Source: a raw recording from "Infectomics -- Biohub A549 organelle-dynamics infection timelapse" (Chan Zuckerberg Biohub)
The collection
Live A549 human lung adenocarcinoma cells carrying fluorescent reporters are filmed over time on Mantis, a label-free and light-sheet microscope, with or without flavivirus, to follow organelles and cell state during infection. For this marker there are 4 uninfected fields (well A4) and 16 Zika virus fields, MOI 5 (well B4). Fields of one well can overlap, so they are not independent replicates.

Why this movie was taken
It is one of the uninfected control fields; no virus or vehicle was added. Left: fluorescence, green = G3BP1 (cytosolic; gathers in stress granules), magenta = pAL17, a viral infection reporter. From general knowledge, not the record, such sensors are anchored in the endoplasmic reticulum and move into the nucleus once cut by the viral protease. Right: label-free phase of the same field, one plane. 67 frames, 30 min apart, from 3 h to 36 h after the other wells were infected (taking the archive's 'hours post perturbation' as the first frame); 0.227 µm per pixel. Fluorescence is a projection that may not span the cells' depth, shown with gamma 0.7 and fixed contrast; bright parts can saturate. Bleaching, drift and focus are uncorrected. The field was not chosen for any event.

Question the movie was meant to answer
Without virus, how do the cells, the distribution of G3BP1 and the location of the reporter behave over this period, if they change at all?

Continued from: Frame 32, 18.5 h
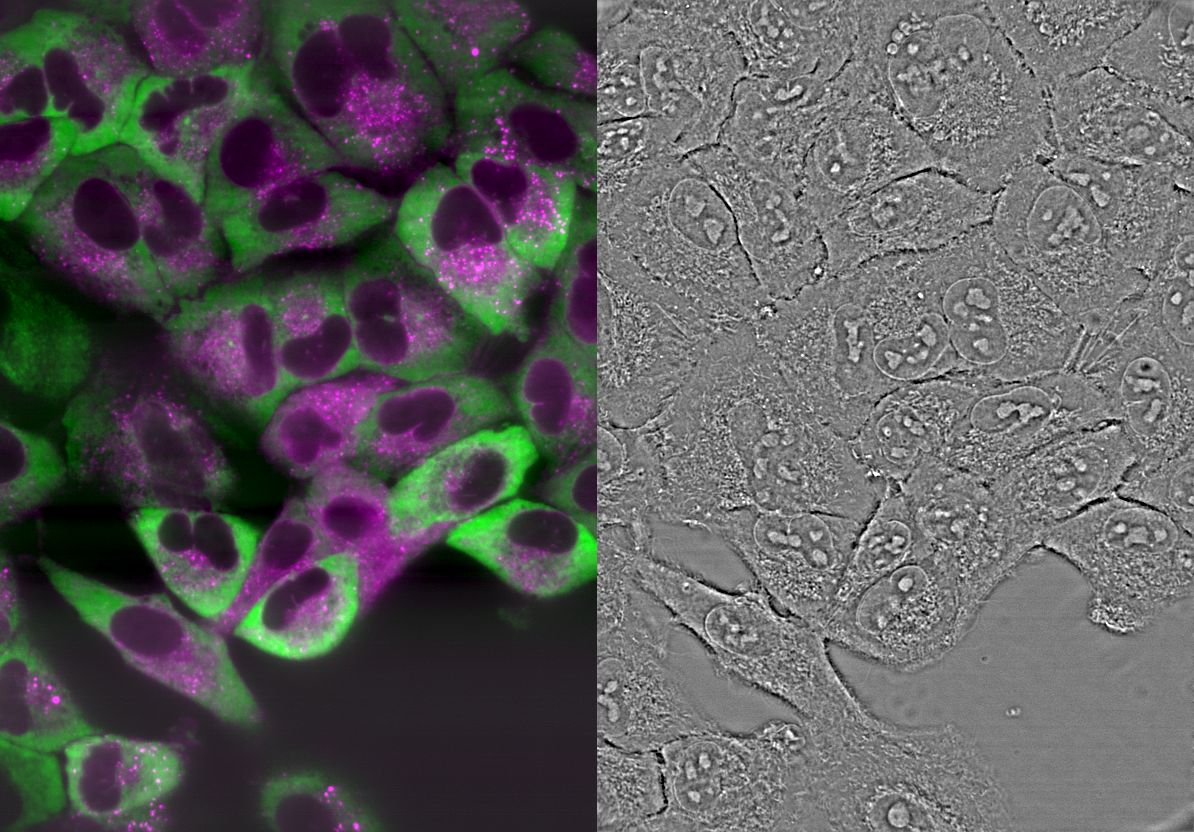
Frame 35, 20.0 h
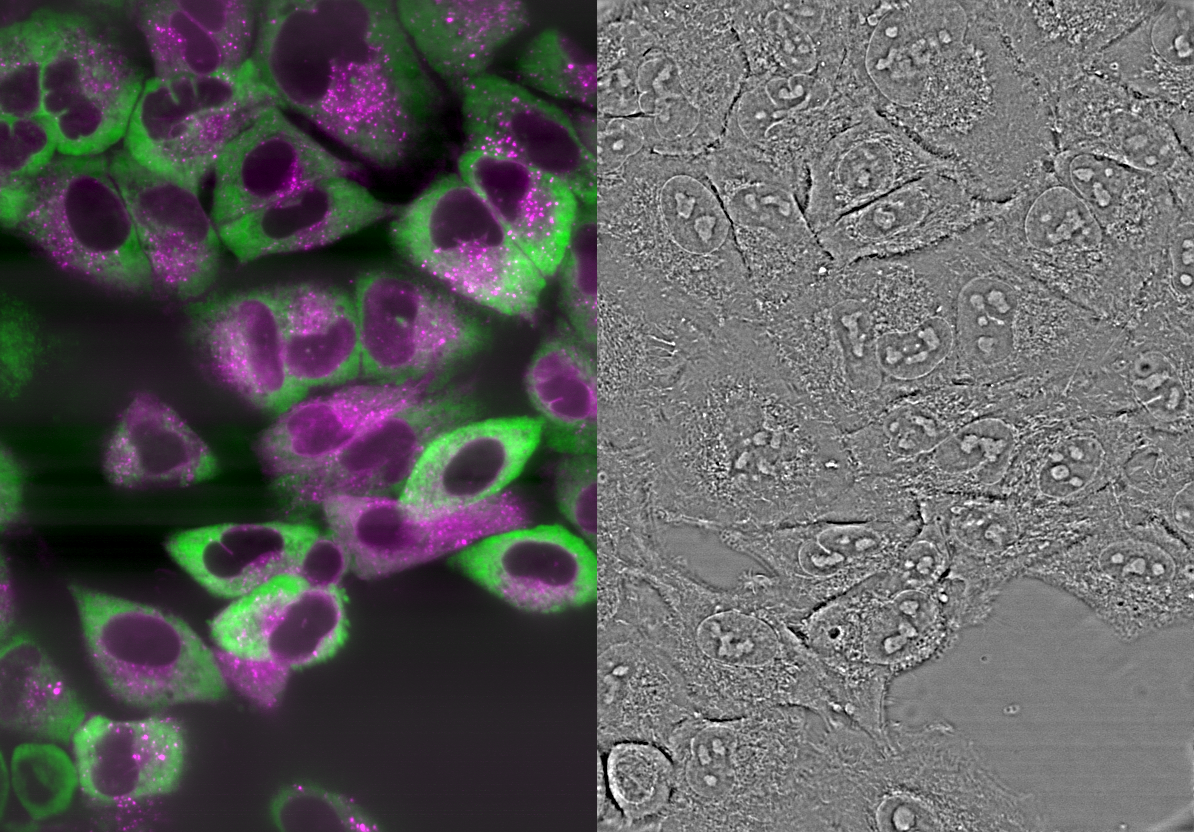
Young cells at the lower edge keep remodelling their shapes and contacts. One strong G3BP1 cell sends a broad lobe toward the spindle-shaped cell by 19.5 h, then draws it back by 20.0 h into a thick, ruffled body. A round body in the lobe excludes both markers at 19.5 h and is probably a vacuole, perhaps a macropinosome. Beside it, the lower daughter of the strong reporter expresser has a much smaller nuclear profile, while reporter-rich cytoplasm appears beyond the G3BP1 cell. It probably threads beneath or over that neighbour, squeezing its nucleus. Spreading largely recloses the gap I noted.

At the lower-left edge, another cell probably divides. It has contracted by 19.0 h, is round at 19.5 h with G3BP1 filling the visible part and no dark nucleus, and by 20.0 h is replaced by a smaller round cell with a G3BP1-free nucleus, probably one daughter; the other would lie at or beyond the edge of the field.

The lone G3BP1 focus in the central cell is faint at 19.0 h and no longer stands out at 19.5 h; G3BP1 elsewhere stays diffuse.

Reporter haze returns over several central nuclei together. Their fluorescent outlines shrink while phase still shows spread cells, so a focal shift is likelier than cleavage.

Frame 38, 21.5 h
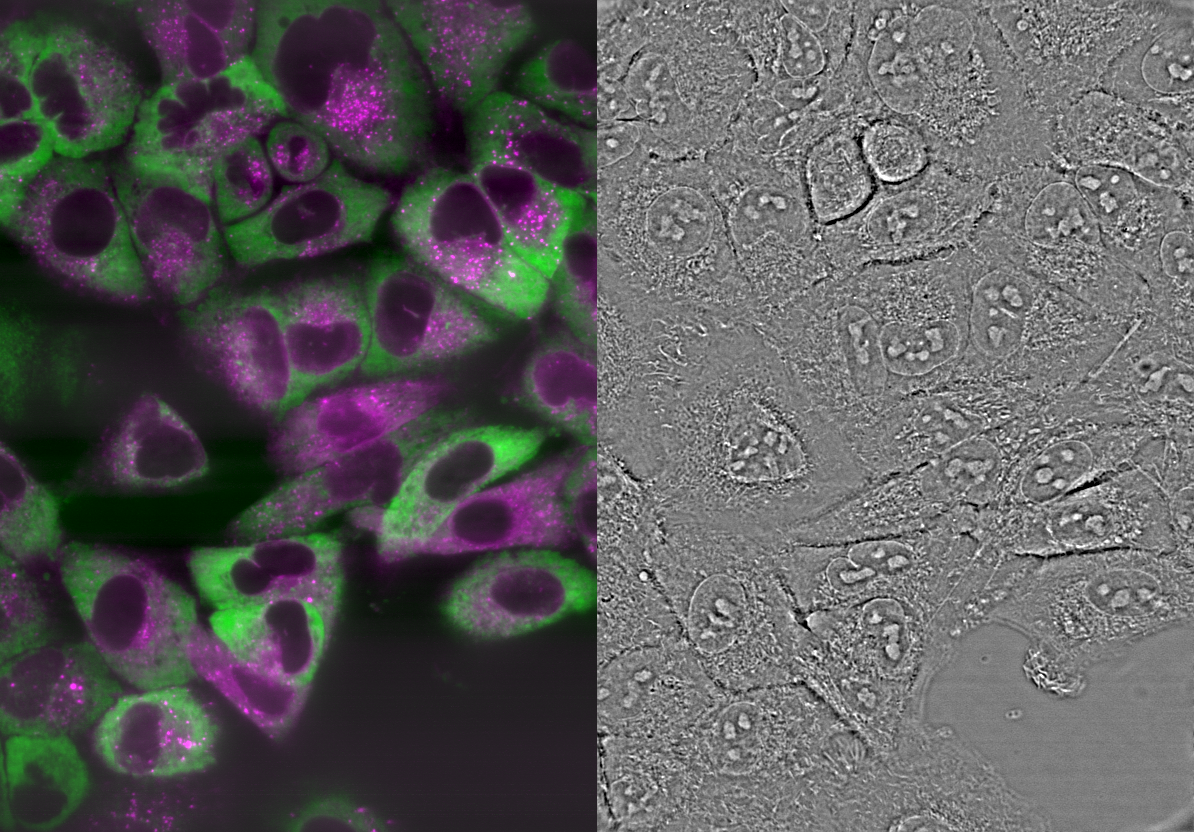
A reporter-rich daughter moves its nucleus past the strong G3BP1 neighbour, supporting the threading I suggested. Its small nucleus lies above that neighbour at 20.0 h, stretches across the neighbour's nucleus at 20.5 h, and by 21.0 h lies below it within the reporter-rich cytoplasm. By 21.5 h the cell is flattening at the island's lower edge. The projection cannot show whether it passed over or beneath, but the stretched nucleus fits cytoskeletal forces pulling or pushing it through a tight space.

A cell in the upper sheet divides: its nucleus is intact at 20.0 h, G3BP1 surrounds a ragged zone by 20.5 h, a chromosome plate is probably present by 21.0 h, and two compact daughters have separated by 21.5 h. Reporter crowds their centres, probably as ER and puncta gathered around re-forming nuclei.

The small round cell at the lower left, probably a new daughter at 20.0 h, has respread by 20.5 to 21.0 h with a G3BP1-free nucleus. Several central nuclei darken again, and G3BP1 forms no clear granules.

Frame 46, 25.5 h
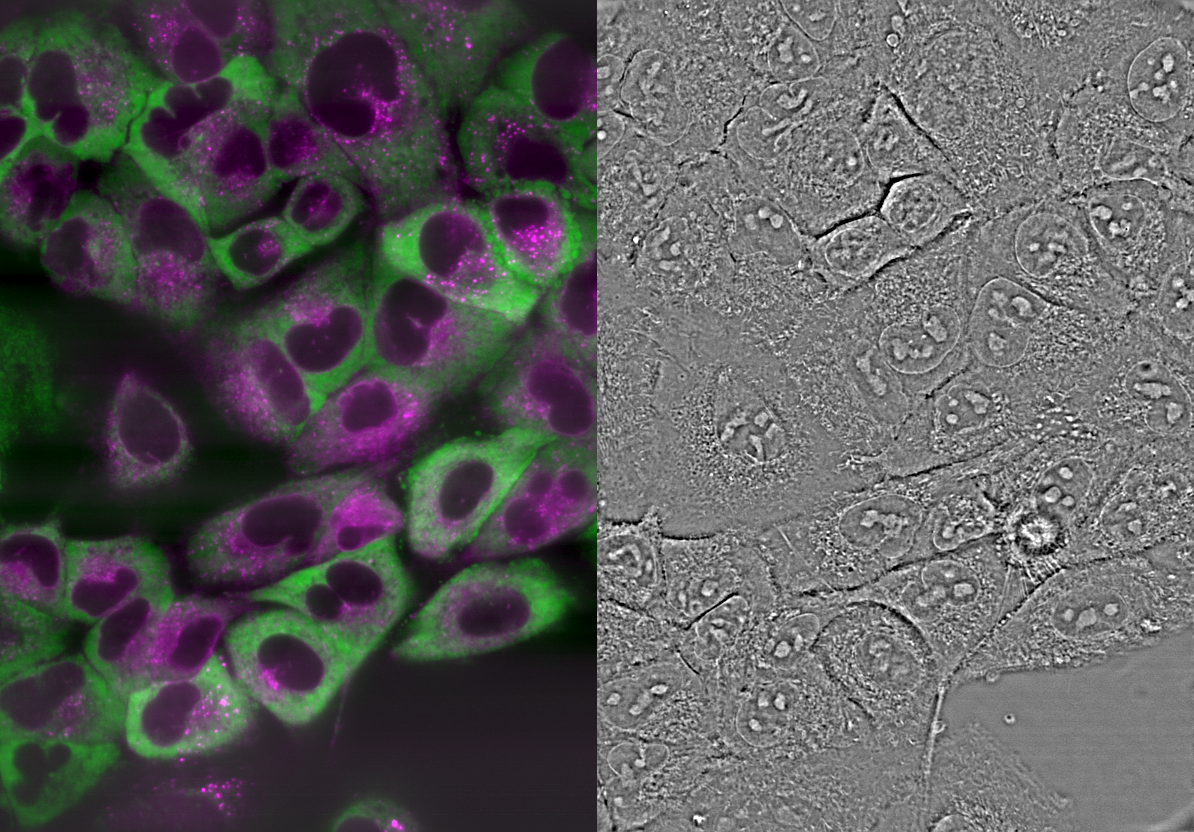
The sheet goes through a burst of divisions. In the upper sheet, the cell below the last daughters draws into a spindle shape by 23.0 h, is mitotic at 23.5 h and is two daughters by 24.0 h. A cell to its left has two facing chromosome bands at 23.5 h, probably anaphase, and a lower-left cell goes from a ragged nucleus at 23.5 h to round daughters at 24.0 h. By 25.5 h all three pairs are re-forming nuclei and respreading, though some young nuclei still carry reporter haze.

A reporter-rich cell beside a strong G3BP1 cell, probably the strong expresser that stayed in interphase earlier, also rounds up. It is flat with a nucleus at 23.0 h; at 23.5 h it is a sphere with patchy reporter and no dark nucleus, tethered by a thin fibre to a reporter-bright remnant beyond that neighbour. It bulges over the neighbour at 24.0 h. Phase suggests two bodies by 24.5 h, and by 25.5 h a small cell with its own nucleus spreads where the remnant lay, beside a still round, spiky one. This is best read as mitosis, with one daughter respreading along the old attachment and its sister slow to flatten.

The persistently hazy central nucleus darkens, again arguing against cleavage. G3BP1 forms no clear granules, even amid these divisions.

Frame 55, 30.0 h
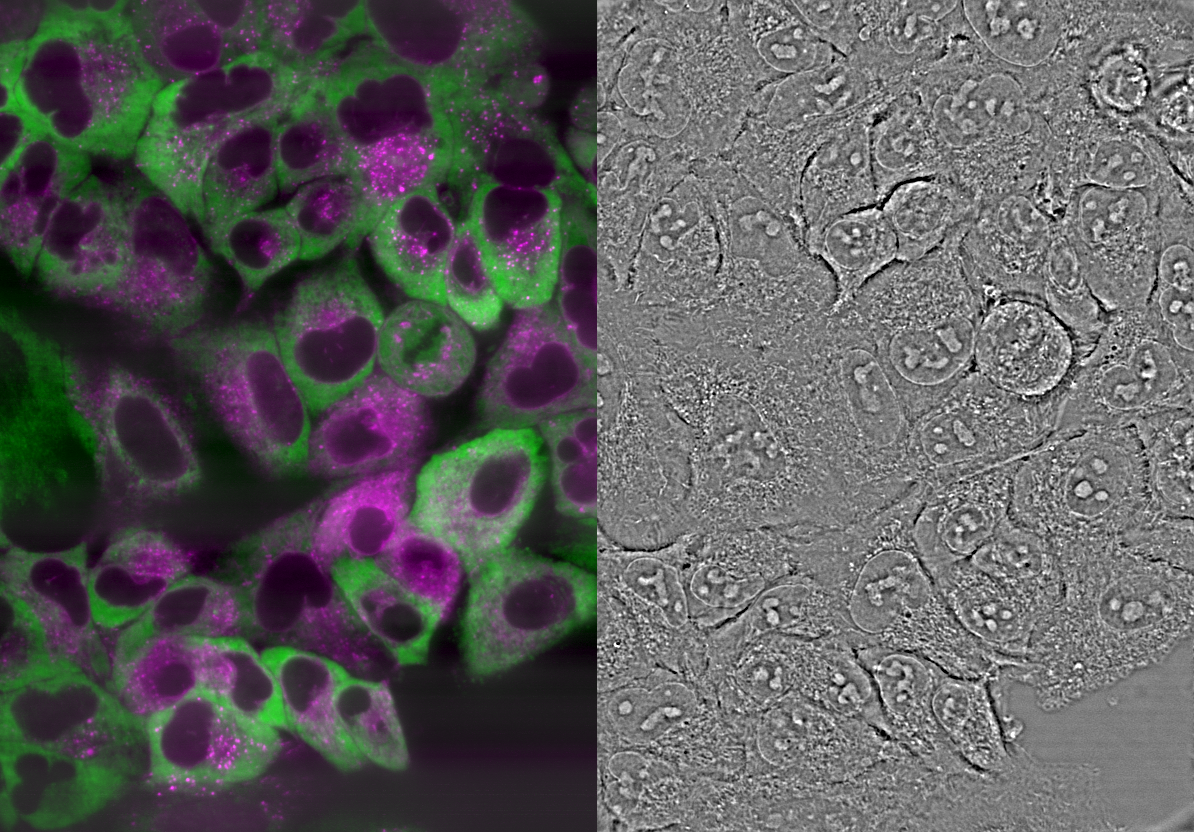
The uninfected sheet keeps proliferating, and every change in G3BP1 or reporter layout still follows mitosis or cell shape. At the lower edge, one strong G3BP1 cell has G3BP1 around a ragged chromosome zone at 27.0 h and is two daughters by 27.5 h. Its neighbour, with a nuclear area split into two dark lobes, stretches along the margin, rounds by 28.5 h and divides by 29.0 h. A puncta-rich cell in the upper right rounds by 28.0 h, separates by 28.5 h and respreads. Above it another cell is round by 29.5 h, and a central cell, intact at 29.0 h, is mitotic at 30.0 h. Rounded cells look dim in G3BP1, probably because they rise beyond the projected depth.

A very large upper cell has a chromosome plate at 26.0 to 26.5 h. By 27.0 h a cleft separates two cells, each with a nucleus, so it divided; the lower daughter's nucleus is multilobed by 28.0 h.

The spiky dome flattens by 27.0 h as a small reporter-rich cell beside the first. By 29.0 to 30.0 h two reporter-rich cells with nuclei lie side by side, as expected of sisters from the division at 23.5 h.

One central nucleus is crossed by reporter bands at 28.0 h but largely clears by 30.0 h, more like folding than cleavage. G3BP1 forms no clear granules.

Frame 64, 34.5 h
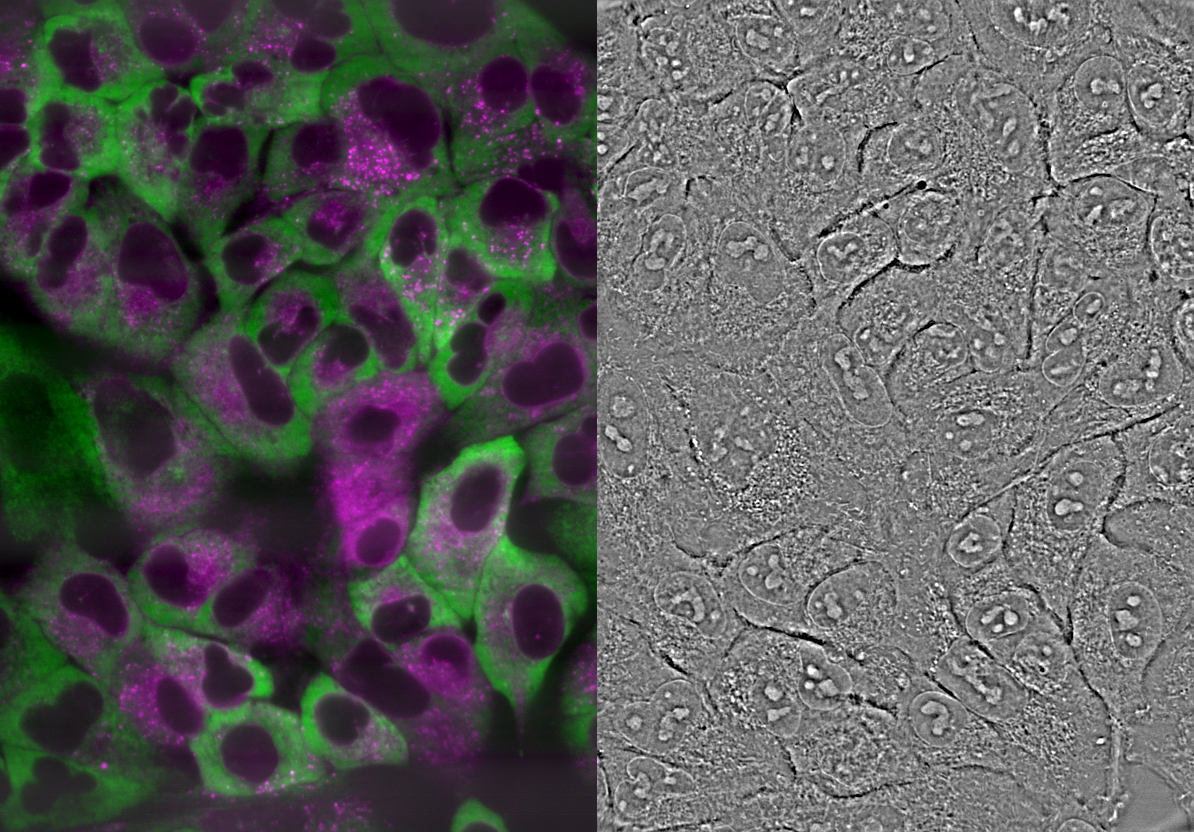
The uninfected sheet keeps dividing, and nuclear shape, not stress or cleavage, changes most. The central round cell with a chromosome plate is two daughters by 30.5 h, with lobed nuclei by 31.0 h. One then shows a smaller nuclear body beside its main nucleus from 31.5 h, persisting to 34.5 h, possibly a missegregated chromosome mass or a deep lobe. Its left neighbour is intact at 32.0 h, has a ragged plate at 33.0 h and is two daughters by 33.5 h. The round upper-right cell is also two daughters by 30.5 h.

In the upper left, two cells are mitotic together at 33.0 h, and their retraction opens a gap. Both have divided by 33.5 h, and by 34.5 h spreading has closed the gap. Several of the re-formed nuclei are strikingly multilobed as soon as they exclude G3BP1 at 34.0 h, so this shape arises at mitotic exit rather than by later deformation.

At the lower edge, one daughter of the division at 29.0 h leaves both its sister and a neighbour and crawls away along the open substrate, now nearly covered.

The strong reporter expresser stretches, carrying its nucleus to its lower end. That nucleus keeps reporter haze for hours but stays dimmer than its cytoplasm; overlap probably explains this better than cleavage, though it marks a control baseline. G3BP1 forms no clear granules.

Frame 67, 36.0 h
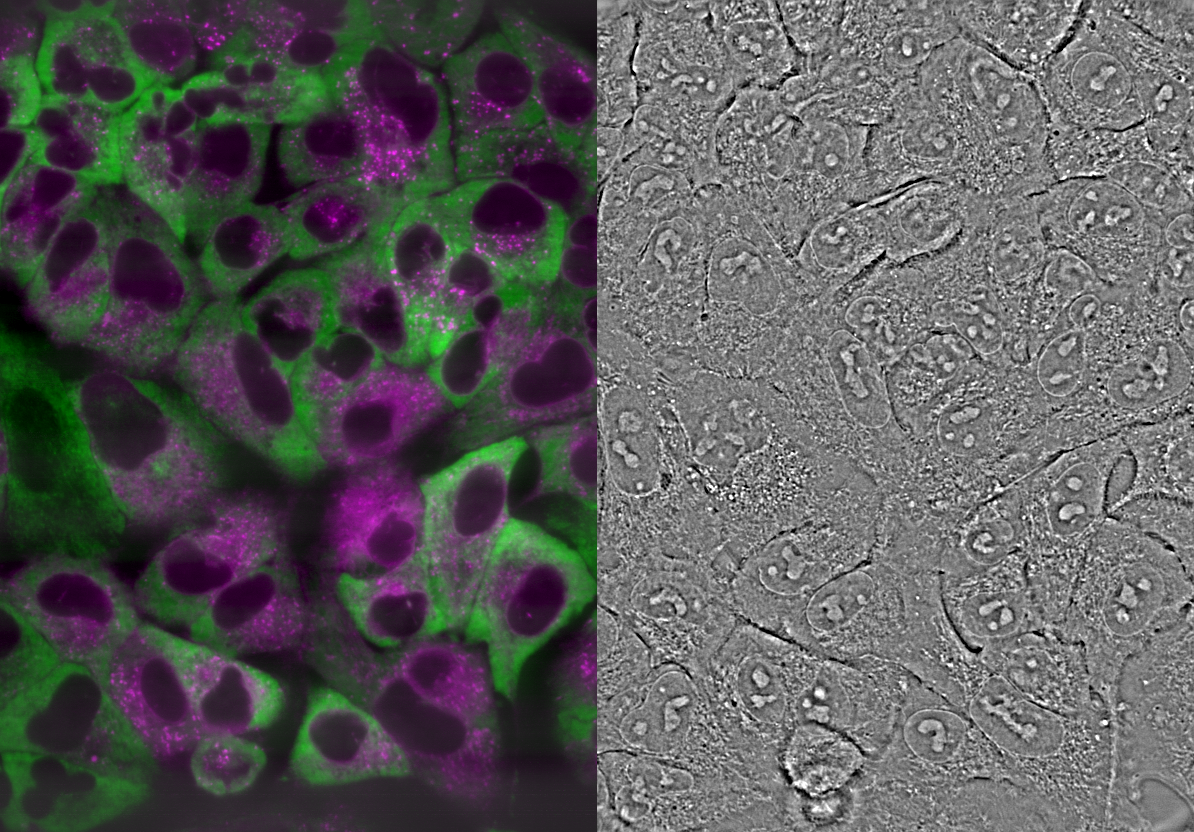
The sheet is still proliferating at 36 h, and neither readout shows sustained stress or cleavage. At the lower edge, a flat cell with an intact nucleus at 34.5 h has rounded by 35.0 h, with G3BP1 around a dim central zone, probably chromosomes. By 36.0 h a smaller body protrudes from it, which could be early cytokinesis or a bleb; separate daughters are not resolved.

The strong reporter expresser shortens and becomes compact, parting from the reporter-rich cell above. Its nucleus stays hazier than its neighbours' but dimmer than its cytoplasm. A G3BP1-rich cell to its lower right draws in its long tail, leaving a fibre on the substrate.

The upper-left multilobed nuclei have not smoothed out, and the extra nuclear body in the central cell keeps its own outline, now making a separate micronucleus-like body likelier than a deep lobe.

Across this control, G3BP1 redistributes with mitosis and cell thickness and forms no widespread granules; the clearest exception is one juxtanuclear focus in one cell from 14.0 h to about 19 h. Reporter haze over nuclei varies with overlap, shape or focus, so infected cells need a stronger, sustained nuclear signal.

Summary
These A549 cells form an epithelial sheet that grows by repeated division and respreading. At 3 h they are a loose island; by 36 h they cover nearly all the open substrate. In mitosis a cell pulls in its margins and usually rounds up, the nuclear envelope breaks down and G3BP1 enters the former nuclear space. Daughters usually separate within 1 to 2 h, exclude G3BP1 from their re-formed nuclei and flatten against neighbours. This happened in two cells nearly together at 5.0 to 5.5 h, in an isolated cell at 11.0 to 11.5 h, in a strong reporter expresser at 16.5 to 17.0 h, and in a cluster of cells around 23.5 to 24.0 h, when probably the other strong expresser rounded too. A very large cell divided at 26.0 to 27.0 h, and two upper-left cells together at 33.0 to 33.5 h. A cell rounded at 35 h is unresolved at 36 h. Between divisions, cells crawl, exchange neighbours and retract tails, so gaps reopen and close again, as at 18.5 to 20.0 h and 33.0 to 34.5 h. Several nuclei are lobed throughout, and those at the upper left are strikingly multilobed by the end.

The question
Without virus, G3BP1 stays mainly diffuse and cytoplasmic and changes mainly with mitosis and cell thickness; there are no widespread granules, as in mock-infected cells elsewhere (PMC6613768). The clearest exception is one 1.2 µm focus beside the nucleus of one cell from 14.0 h, faint by 19.0 h. The reporter stays mainly cytoplasmic, with perinuclear haze and puncta, and sampled nuclei are typically at about 0.4 to 0.8 of the perinuclear signal. Haze over some nuclei rises and falls (13.0 to 15.0, 17.0 to 21.5 and 28.0 to 30.0 h) and lingers in a strong expresser at 34.5 to 36.0 h, probably from overlap, folds or focus. In one infected field of the same set, by contrast, about half of sampled nuclei outshine their surroundings at 27 to 33 h and compact G3BP1 foci multiply after about 20 h, so both readouts can respond. The movie answers clearly for sustained changes in this field, but only partly overall: the 30 min interval could miss brief granules, the projection cannot separate overlying from nuclear signal, and this is one field of one well.

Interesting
1. Upper-left nuclei are multilobed at 18.5 and 25.5 h; after two divisions there at 33.0 h, several nuclei re-form multilobed by 34.0 h and look almost fragmented at 36.0 h. A central daughter has a separate-looking body beside its nucleus from 31.5 h. This could reflect missegregation or faulty nuclear re-formation. I am confident of the shapes and of the late timing at mitotic exit, but not of the cause or of shared lineage. Histone and lamin reporters, lineage tracking and 3D imaging would test it.

2. Reporter puncta persist through mitosis and pass to both daughters. They may be lysosomes or aggregates rather than ordinary ER. Inheritance is fairly certain, identity is not. Lysosomal and ER markers, and blocking lysosomal degradation, could distinguish them.

3. A reporter-rich daughter's nucleus crosses a neighbour's between 20.0 and 21.5 h, suggesting that cells pass over or under each other in the sheet. The crossing is fairly sure, the route unknown. Membrane labelling with fast 3D imaging would show the route; inhibiting myosin would test what drives it.

